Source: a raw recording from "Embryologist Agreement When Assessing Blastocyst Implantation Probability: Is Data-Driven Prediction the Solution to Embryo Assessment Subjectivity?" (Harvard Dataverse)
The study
The deposit holds 143 transmitted-light time-lapse recordings, each of one human IVF embryo. Its spreadsheets show that embryologists and a model graded the videos for implantation probability. There are no treatment or control groups.

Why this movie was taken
It is one of that collection, not chosen for what it shows, so it may be uneventful. One living embryo lies in a round microwell of a time-lapse incubator (EmbryoScope-type, inferred); the large bright ring is the well wall. Grey is label-free transmitted light at one focal plane, with no fluorescent marker, so structures out of focus may be missed. There are 479 frames, about 15 min apart (slightly uneven), from 0.1 h to 119.7 h on the instrument's clock; frame 100 = 24.8 h, 200 = 49.8 h, 300 = 75.0 h, 400 = 100.0 h. Clock zero is inferred to be insemination. Pixel size, insemination method and culture conditions are unknown; no stimulus is recorded. Made from compressed MP4, shrunk from 500 to 360 px, corner labels blanked, one fixed contrast, no registration. Abrupt whole-field jumps in position, focus or brightness are probably instrumental.

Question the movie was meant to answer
How does this embryo change in form over the recording, and when?

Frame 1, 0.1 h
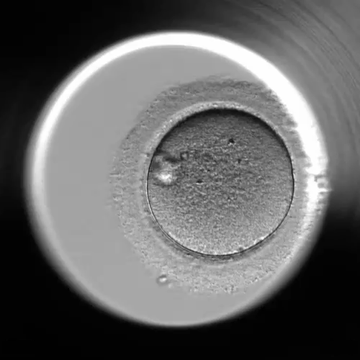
The subject is a human egg at the very start of development, a single large cell inside its zona pellucida, the thick glycoprotein coat that forms the granular halo around it. In other human embryos, the fertilising sperm triggers calcium oscillations, cortical granules harden the zona, and the egg completes meiosis II and expels a second polar body. Two pronuclei then form, meet and break down before first cleavage at roughly a day. Maternal RNAs and proteins run the early divisions, with major embryonic genome activation around the four- to eight-cell stage, followed by compaction and a blastocyst around day 5. The recording tests how far, and on what schedule, this embryo follows that path.

At present the cell is undivided and round, with a smooth, taut surface and almost no perivitelline space. Its cytoplasm is finely granular with a few dark inclusions, and no pronucleus is visible, as expected minutes after insemination. The refractile patch at one edge may be the first polar body lying over or under the egg, a vacuole, or a disturbance left by sperm injection; one focal plane cannot decide. The absence of cumulus cells this early suggests the egg was stripped for injection (ICSI), but that is a guess.

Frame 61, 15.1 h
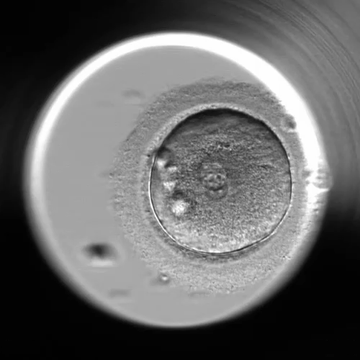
The egg has become a zygote: two small round structures appear near its centre at about 11.1–11.4 h, and by 15.1 h they have resolved into what look like two overlapping pronuclei with several dark nucleolar precursor bodies. Overlap in one focal plane makes the count of two tentative. In other human zygotes, sperm-aster microtubules and dynein bring the parental pronuclei together, while DNA replicates inside them.

Before this, the cell shrank by about 6% in diameter within the first two hours, opening a narrow perivitelline space, then regained most of that size by 15.1 h. Cortical contraction after activation or water loss and regain could each explain this. New refractile material appeared abruptly along the same edge as the original patch at about 6.1 h, then split and shifted; it is probably the second polar body, which in other human zygotes can fragment or move like an amoeba (PMC11989818). The original patch persists there, which favours a polar body over a transient injection disturbance.

By 15.1 h the outer cytoplasm has become smoother and the granules more central, probably because microtubule-based transport draws mitochondria and other organelles inward around the pronuclei.

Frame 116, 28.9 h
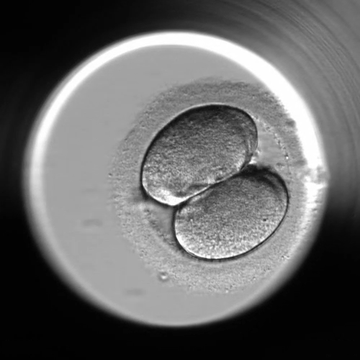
The zygote has completed its first mitosis and is now a two-cell embryo. At 17.4 h two pronuclei with distinct outlines are visible, firming up the earlier tentative count. They enlarge and turn relative to each other, and by 24.4 h their nucleolar precursor bodies are gathered mostly near the shared border. In other human zygotes this clustering brings the parental chromosomes together before spindle assembly.

The pronuclear envelopes break down between 25.5 and 25.8 h, presumably through CDK1 activation, and the granules spread evenly. From about 26 to 28 h the cell surface flattens into facets that draw away from the zona, then the cell rounds up fully at 28.1 h, just before it divides. This fits a cortex whose tension changes as the cell enters and passes through mitosis.

A furrow cuts in at 28.4 h, and by 28.6 h an actomyosin ring has presumably split the zygote into two similar-sized cells with little fragmentation. The furrow runs roughly along the earlier line through both pronuclei, an alignment also recorded in other human zygotes (PMC13221487), although the cell may have rotated. No nuclei are visible yet, as expected so soon after division. The polar bodies can no longer be identified with confidence.

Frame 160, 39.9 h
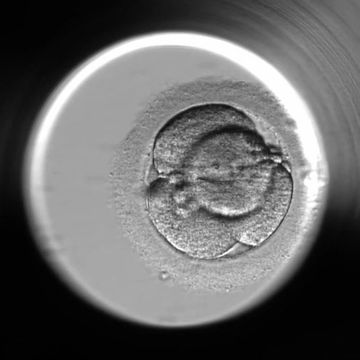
The embryo has completed its second round of cleavage and now appears to have four cells, at least three of them certain because one round cell overlaps the others. This crossed arrangement suggests that the two spindles lay at an angle to each other.

Soon after first cleavage, at 30.6 h, the upper cell throws out folds and lobes near the cleft, probably from a still-active actomyosin cortex. By 34.4 h these have largely smoothed away, suggesting reabsorption, though small vesicles or fragments remain in the cleft. The cells press together through 32.6–34.4 h, blurring their border. No nucleus is clearly resolved, and a dark spot that persists through division is more likely an inclusion than a nucleolus.

By 38.1 h the cells have smoother, sharper outlines, probably because they are rounding for mitosis. Both are still undivided at 39.4 h and apparently divide within the next half-hour. The second cycle of about 11 h and the near-synchrony fit other human embryos, in which maternal products still drive this cycle.

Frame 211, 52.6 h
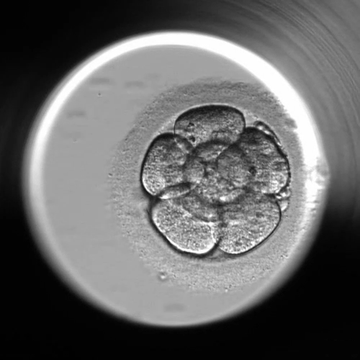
The embryo has gone through most of its third round of cleavage, and now has at least six cells, probably seven. Five form a scalloped ring, with one or more stacked over the centre.

By 42.1 h four cells are distinct, in a roughly tetrahedral packing that confirms the earlier tentative count. They then hold their number through 48.4 h, while the rounded left cell spreads against its neighbours. This is probably interphase, with a softer cortex and adhesion widening the contacts as DNA replicates.

Three of the four cells then divide in turn within about an hour and a half: the top cell at about 49.8 h, the left cell at about 50.4 h, and the large overlying cell at about 51.1 h. The lower right cell keeps a single outline through 52.6 h, so the cells are out of step. Cleavage partitions existing cytoplasm without growth, so the embryo's overall size barely changes.

In other human embryos, major genome activation begins around this stage, but these images cannot show it. The deep clefts show that compaction has not begun. A few small fragments or polar-body remnants persist at the edge.

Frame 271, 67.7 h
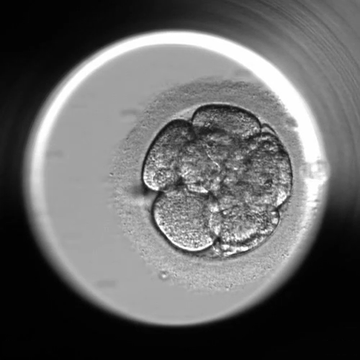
The embryo completes its third cleavage with one late division, then enters a long pause, probably interphase. The lower right cell, the last of the four to divide, is whole at 55.1 h; by 55.4–55.6 h two crossing outlines replace it, taking the likely count from seven to eight. As it divides, one daughter throws out clear, refractile blebs, and by 57.6 h it has rounded up beside a crescent of beaded material against the zona, while its sister slips beneath the neighbouring cell. The blebs have probably pinched off as membrane-bound fragments, since they persist and are not quickly reabsorbed.

From 57.6 to 65.2 h the outer cells keep their places and deep clefts persist. In other human embryos, this longer cycle overlaps major genome activation, which is invisible here.

By 67.7 h the cells begin moving again: the left cell lengthens along the zona, central borders blur, and the small cell spreads toward its fragments. This could be the fourth cleavage round or early E-cadherin-dependent, actomyosin-driven adhesion. The lower left cell remains sharply separate, so the embryo has not compacted.

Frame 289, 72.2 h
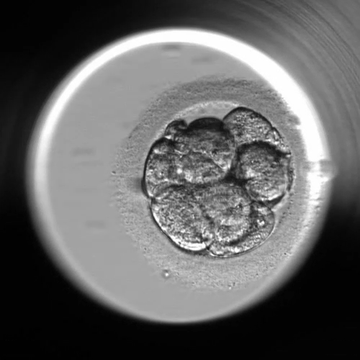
The embryo has entered its fourth cleavage round, with cells dividing out of step rather than compacting; this favours the cleavage reading of the movements that began at 67.7 h. At 67.9 h two overlapping outlines abruptly replace the lower left cell. One becomes a small rounded cell that shrinks away from the zona by 69.2 h; a thin outer contour with a clear, refractile crescent stays behind against the zona. The cell probably divided with one daughter partly out of focus, though a large cortical bleb could add to the crescent. The rounded cell spreads back by about 70.2 h.

The left cell gives way to smaller outlines at 70.2–70.7 h, and between 70.7 and 71.4 h the broad top cell is replaced by smaller rounded cells, opening space beneath the zona. The large right-hand mass resolves into a smaller round cell by 72.2 h, through division or rearrangement. With hidden cells the total is probably ten or more.

Small vesicles appear beside the left and top cells by 70.2 h, probably shed during division. Deep clefts show that strong adhesion has yet to flatten the cells together.

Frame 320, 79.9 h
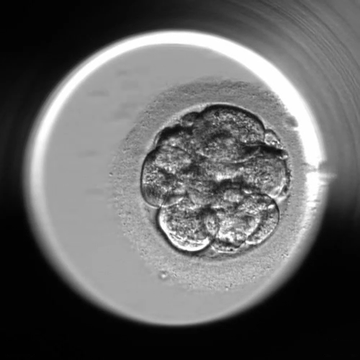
The embryo's burst of fourth-round rearrangement slows, and it settles into a crowded morula-stage cluster, probably of ten to sixteen cells, though stacking prevents a count. Change is fastest up to 74.7 h. The upper cells fill the space beneath the zona by 73.4 h and meet at a sharp cleft, which one broad outline replaces by 74.7 h, more likely because a cell slid or spread over its neighbour than because two cells fused.

From 76.2 to 78.7 h the outer cells mostly keep their places, while central borders remain hard to trace. Overlap could explain this, but E-cadherin contacts may also be starting to widen. In other human embryos, actomyosin tension at the outer surface then drives compaction; here, deep outer clefts show that this is not yet established.

At 79.9 h the lower right cell is probably dividing: within a quarter of an hour its smooth oval outline gives way to overlapping contours with a notch between two lobes. The left-hand cell bulges over its lower neighbour, through division or renewed cortical movement. A small vesicle beside the top cell persists from 76.2 h without clear reabsorption.

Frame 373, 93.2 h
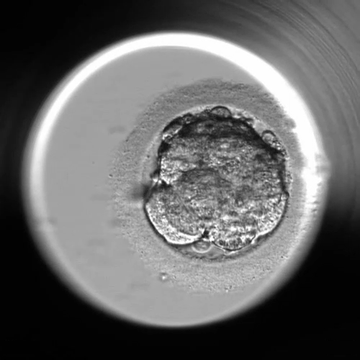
The embryo finishes a late division, compacts into a morula, then begins to loosen locally. By 80.4 h the lower right cell has separated into two smaller ones, and individual cells are still traceable at 82.2 h. By 84.4 h their borders blur and the lower clefts shallow, and by 86.7 h the cells form one nearly continuous mass that pulls away from the zona along its upper side. In other human embryos, this comes mainly from actomyosin tension at the cells' outer surfaces, with E-cadherin holding the contacts together; the speed and smoothing here fit that.

Small rounded bodies stay outside the mass beneath the zona, probably fragments or small excluded cells that do not share in the adhesion. The compact form holds through 90.9 h.

From 92.4 h a broad rounded contour emerges at the left, and by 93.2 h a notch on the left and a cleft below have reopened on either side of it, while the upper left surface draws in from the zona. A cell rounding for division, or partial relaxation of compaction, could explain this. No clear blastocoel is visible, so cavitation has not demonstrably begun.

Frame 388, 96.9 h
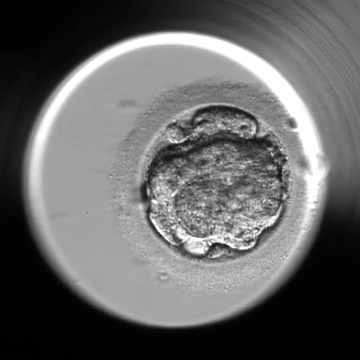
The morula keeps remodelling, with single cells breaking from and rejoining the compact surface while most of the mass stays together. The contour that bulged on the left is a single oval lobe at 93.4 h; by 93.7 h two smaller lobes flank a deep new cleft there, and both flatten against the mass by about 95.2 h. Division of a rounded cell followed by re-adhesion of its daughters fits this sequence best, although two older neighbours parting under a passing rise in cortical tension would look similar.

The upper surface then draws in from the zona through 95.2–95.7 h, and by 96.2 h a large lobe bulges into that space. By 96.9 h it has spread along the zona, with a sharp boundary from the mass. It is probably one or two outer cells that have divided or are losing adhesion; whether they will be excluded is undecided.

A smooth curved border inside the mass, clear from 95.7 h, could edge an early blastocoel, but the granular texture within it favours overlapping cells. Cavitation is still unproven.

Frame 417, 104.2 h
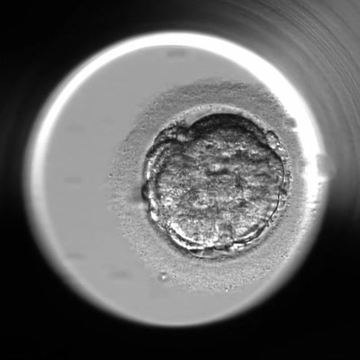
The embryo draws most of its protruding cells back into one rounded mass and is probably moving from morula toward blastocyst. The upper lobe broadens against the mass from 98.2 h; their boundary fades by 101.7 h, and by 102.9 h it forms a smooth shoulder. This favours re-adhesion over the exclusion left open earlier, although a shallow notch remains. The left cleft, deep at 98.2 h, also closes gradually, while the lower right surface pulls in from the zona around 99.4 h and later refills that space.

By 104.2 h a nearly circular contour lies inside a thin rim along the left and lower sides. Outer cells may be flattening into trophectoderm around early fluid, which in other embryos is driven by Na⁺/K⁺-ATPase and retained by tight junctions. Fragments squeezed against the zona could also make this rim, and the interior stays granular, so cavitation is likely but unproven. Small bodies remain outside the mass, and the zona has not clearly thinned.

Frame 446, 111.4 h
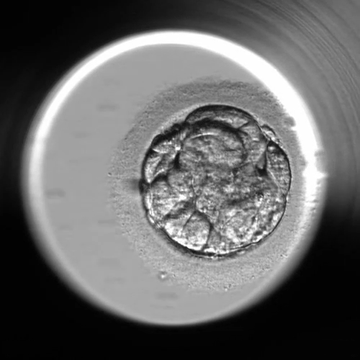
The embryo is probably cavitating and becoming an early blastocyst, with outer cells stretching as fluid gathers between them and the inner cells. The mass broadens first: by about 105.7 h it fills most of the thin rim seen at 104.2 h along its left and lower sides. That rim's outer contour lay inside the zona, with small bodies beyond it, so it was not simply the space beneath the zona; flattened outer cells or a fluid cleft could each have formed it. Small bodies and narrow gaps still separate the embryo from the zona until about 111 h.

Dark clefts open between cells inside the mass from about 105.7 h, and one cell at the upper right rounds up at 106.7–108.2 h before losing its outline, probably in mitosis. From 108.4 h, sharper cell borders and paler areas appear along the left and lower sides. By 111.4 h, thin-walled, clearer compartments line the left, top and right, around a rounded granular mass near the top. In mouse embryos, ion pumping draws water into many small pockets that merge into one blastocoel (PMC8445475); scattered pockets here would fit, though thin, flattened cells could also look clear. The rounded mass may be a future inner cell mass, but its fate is unknown.

The upper surface bulges from 108.4 h, withdraws from the zona at 109.9–110.2 h and refills by 111.4 h, perhaps through contraction or brief fluid leakage. The zona has not clearly thinned, so expansion is only beginning.

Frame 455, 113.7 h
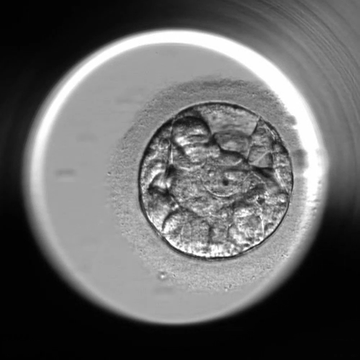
The embryo now swells tightly against its zona, consistent with continuing cavitation and the first slight expansion. By 112.7 h the notches at the upper left and upper right have filled, leaving a smooth, circular outline. The embryo's diameter grows by roughly 3–4% over the interval, and the zona around it thins slightly.

A pale compartment widens beneath the upper zona, mostly by 112.7 h, with smaller ones beside it. Straight, taut partitions suggest tension from fluid pressure, with Na⁺/K⁺-ATPase probably drawing in the water and tight junctions retaining it. These could be separate fluid pockets or stretched outer cells seen face-on; no single blastocoel is clear.

The rounded mass near the top loses its outline by 112.2–112.7 h, and smaller rounded cells appear at the upper left. This weakens its reading as a future inner cell mass. From 112.9 h a curved contour around a dark spot sharpens in the centre; it is probably a cell border, being large for a nucleus at this stage.

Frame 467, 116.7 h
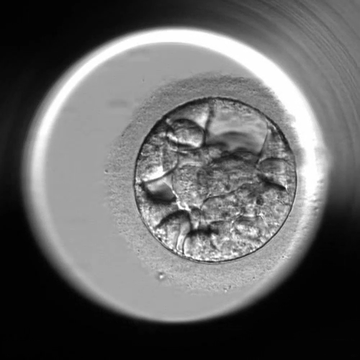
The early blastocyst is expanding steadily. Its diameter grows about 6%, or roughly 18% in volume if spherical, and the zona thins modestly around it. No collapse is visible, so the outer epithelium seems to retain fluid, probably because Na⁺/K⁺-ATPase draws in water faster than it escapes through tight junctions.

The pale compartment beneath the upper zona deepens and widens, pushing against the granular mass below. A second clear pocket opens between cells on the left from 114.7 h and is larger by 116.2–116.7 h. Their growth alongside the embryo strengthens the fluid-pocket reading, although stretched cells seen face-on could contribute. Taut partitions persist, so the pockets have not visibly merged into one blastocoel.

The central contour around a dark spot disappears by 114.2 h, so that cell probably moved out of focus or divided. Rounded cells remain at the upper left, and one becomes distinct on the right by 115.2 h. Overlap still hides any definite inner cell mass.

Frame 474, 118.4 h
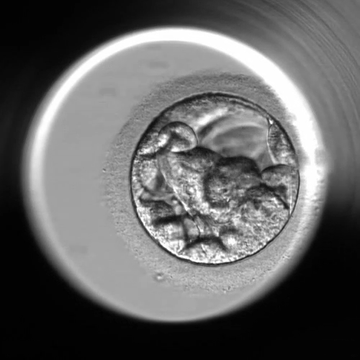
The early blastocyst keeps expanding, but its fluid is still divided between compartments. The embryo's diameter grows nearly another 4%, about 12% in volume if spherical, without collapse and with the zona slightly thinner.

The left pocket shrinks by 117.2 h and almost vanishes by 117.4–117.7 h, then a small pale space returns there by 118.4 h, while the upper compartment widens and narrow clear slots open at the lower left. In mouse embryos, small pockets lose fluid to larger ones under pressure differences (PMC8445475); that could explain the shrinkage, but the return of a space fits better with cells moving over the left pocket and hiding it for a while. The partition to the left of the upper compartment tilts from 117.2 h and becomes a diffuse oblique band, so it may be giving way or moving out of focus; merging is unproven.

On the right, a lens-shaped cell becomes distinct against the zona by 117.9 h, probably trophectoderm being stretched. Below the cavity, a dark, rounded granular mass sharpens at 118.2–118.4 h. It is a candidate inner cell mass, but could be a cell group bulging into focus.

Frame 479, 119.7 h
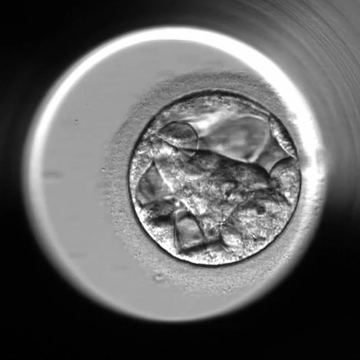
The early blastocyst ends the recording still expanding, with fluid in several compartments rather than clearly in one cavity. Its diameter grows about 2.5% in little over an hour without collapse, so fluid entry still outpaces leakage.

The left pocket enlarges again from 118.7 h, and the narrow slots at the lower left widen into a clear, straight-sided compartment by 119.7 h. The upper compartment gains a sharp curved border on its right, leaving a small angular space beside the lens-shaped cell, which thins against the zona as stretched trophectoderm would.

The dark mass loses its dome, and by 119.4–119.7 h its upper surface is a smooth, taut slope. Spreading cells or fluid pressure could flatten it, and this weakens its reading as an inner cell mass. A dark spot inside a rounded contour at the lower right persists from 118.7 h; a similar spot was already visible in this region at 116.4–116.9 h, before that contour, which favours a long-lived inclusion over a nucleolus. No definite inner cell mass or hatching is visible.

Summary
A fertilised human egg divides its stored cytoplasm into smaller cells, joins them by adhesion and cortical tension, then forms an outer epithelium that pumps in fluid. Here, the egg first shrinks about 6% in diameter and slowly recovers; two probable pronuclei appear at about 11 h and disappear between 25.5 and 25.8 h, and two cells are present by 28.6 h. Four cells are likely by 39.9 h and clear by 42.1 h. Three of them divide at 49.8–51.4 h and the last at about 55.4 h, giving probably eight. After a long pause, a staggered fourth round begins at about 67.9 h, with one cell dividing as late as 80 h. The cells compact between 82.2 and 86.7 h, then several protrude and rejoin from 93.2 to 104.2 h, one of them probably dividing as it does so. Clear compartments appear by 111.4 h. The embryo's diameter then grows about 17% by 119.7 h, roughly 60% in volume if spherical, and the zona thins by roughly a quarter compared with its width around the zygote. Ion-driven water entry behind tight junctions would explain this growth, but neither is visible here. The recording ends with an expanding, unhatched early blastocyst, without a definite inner cell mass.

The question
The movie answers the question partly. It shows the order of forms clearly: one cell (0.1 h), two (28.6 h), four (42.1 h), a deeply cleft cluster of probably seven (52.6 h) and then eight (55.6 h), a compact morula (86.7–90.9 h), a partly loosened morula (93.2 h), an early cavitating embryo (111.4 h) and an expanding blastocyst (119.7 h). The first divisions are bracketed to within about half an hour. Three things remain unresolved: exact cell numbers from the fourth cleavage round onward, because cells overlap; the onset of cavitation, between about 104 and 111 h; and whether an inner cell mass has formed. Times after insemination depend on the inferred clock zero, and implantation potential cannot be read from form alone.

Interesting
1. The embryo expands while clear compartments stay separated by taut partitions (111.4–119.7 h), and one pocket almost vanishes and returns. Fluid pockets may be slow to merge, or cytoplasmic strands, which are described in human blastocysts (PMC10366360), may cross one cavity. I am fairly sure of the partitions, unsure which explanation holds. Three-dimensional imaging with membrane and tight-junction labels, plus an extracellular tracer, would distinguish them.

2. The compacted morula lets cells protrude and then takes them back (93.2–104.2 h). One left-hand lobe becomes two between 93.4 and 93.7 h, which favours mitotic rounding there; passing changes in cortical tension could explain the others. Re-adhesion is likely; the cause is uncertain. Live chromatin and myosin imaging in research-donated embryos would test it.

3. One cell throws out blebs as it divides late (55.4–57.6 h), and small bodies lie outside the compact mass from 86.7 h to about 111 h, but none is distinct at the edge at 119.7 h. They may have been engulfed, reabsorbed, flattened against the zona or hidden out of focus. Confidence in their true loss is low. Tracking labelled fragments through full focal stacks, with a nuclear stain to separate excluded cells from anucleate fragments, would show their fate.

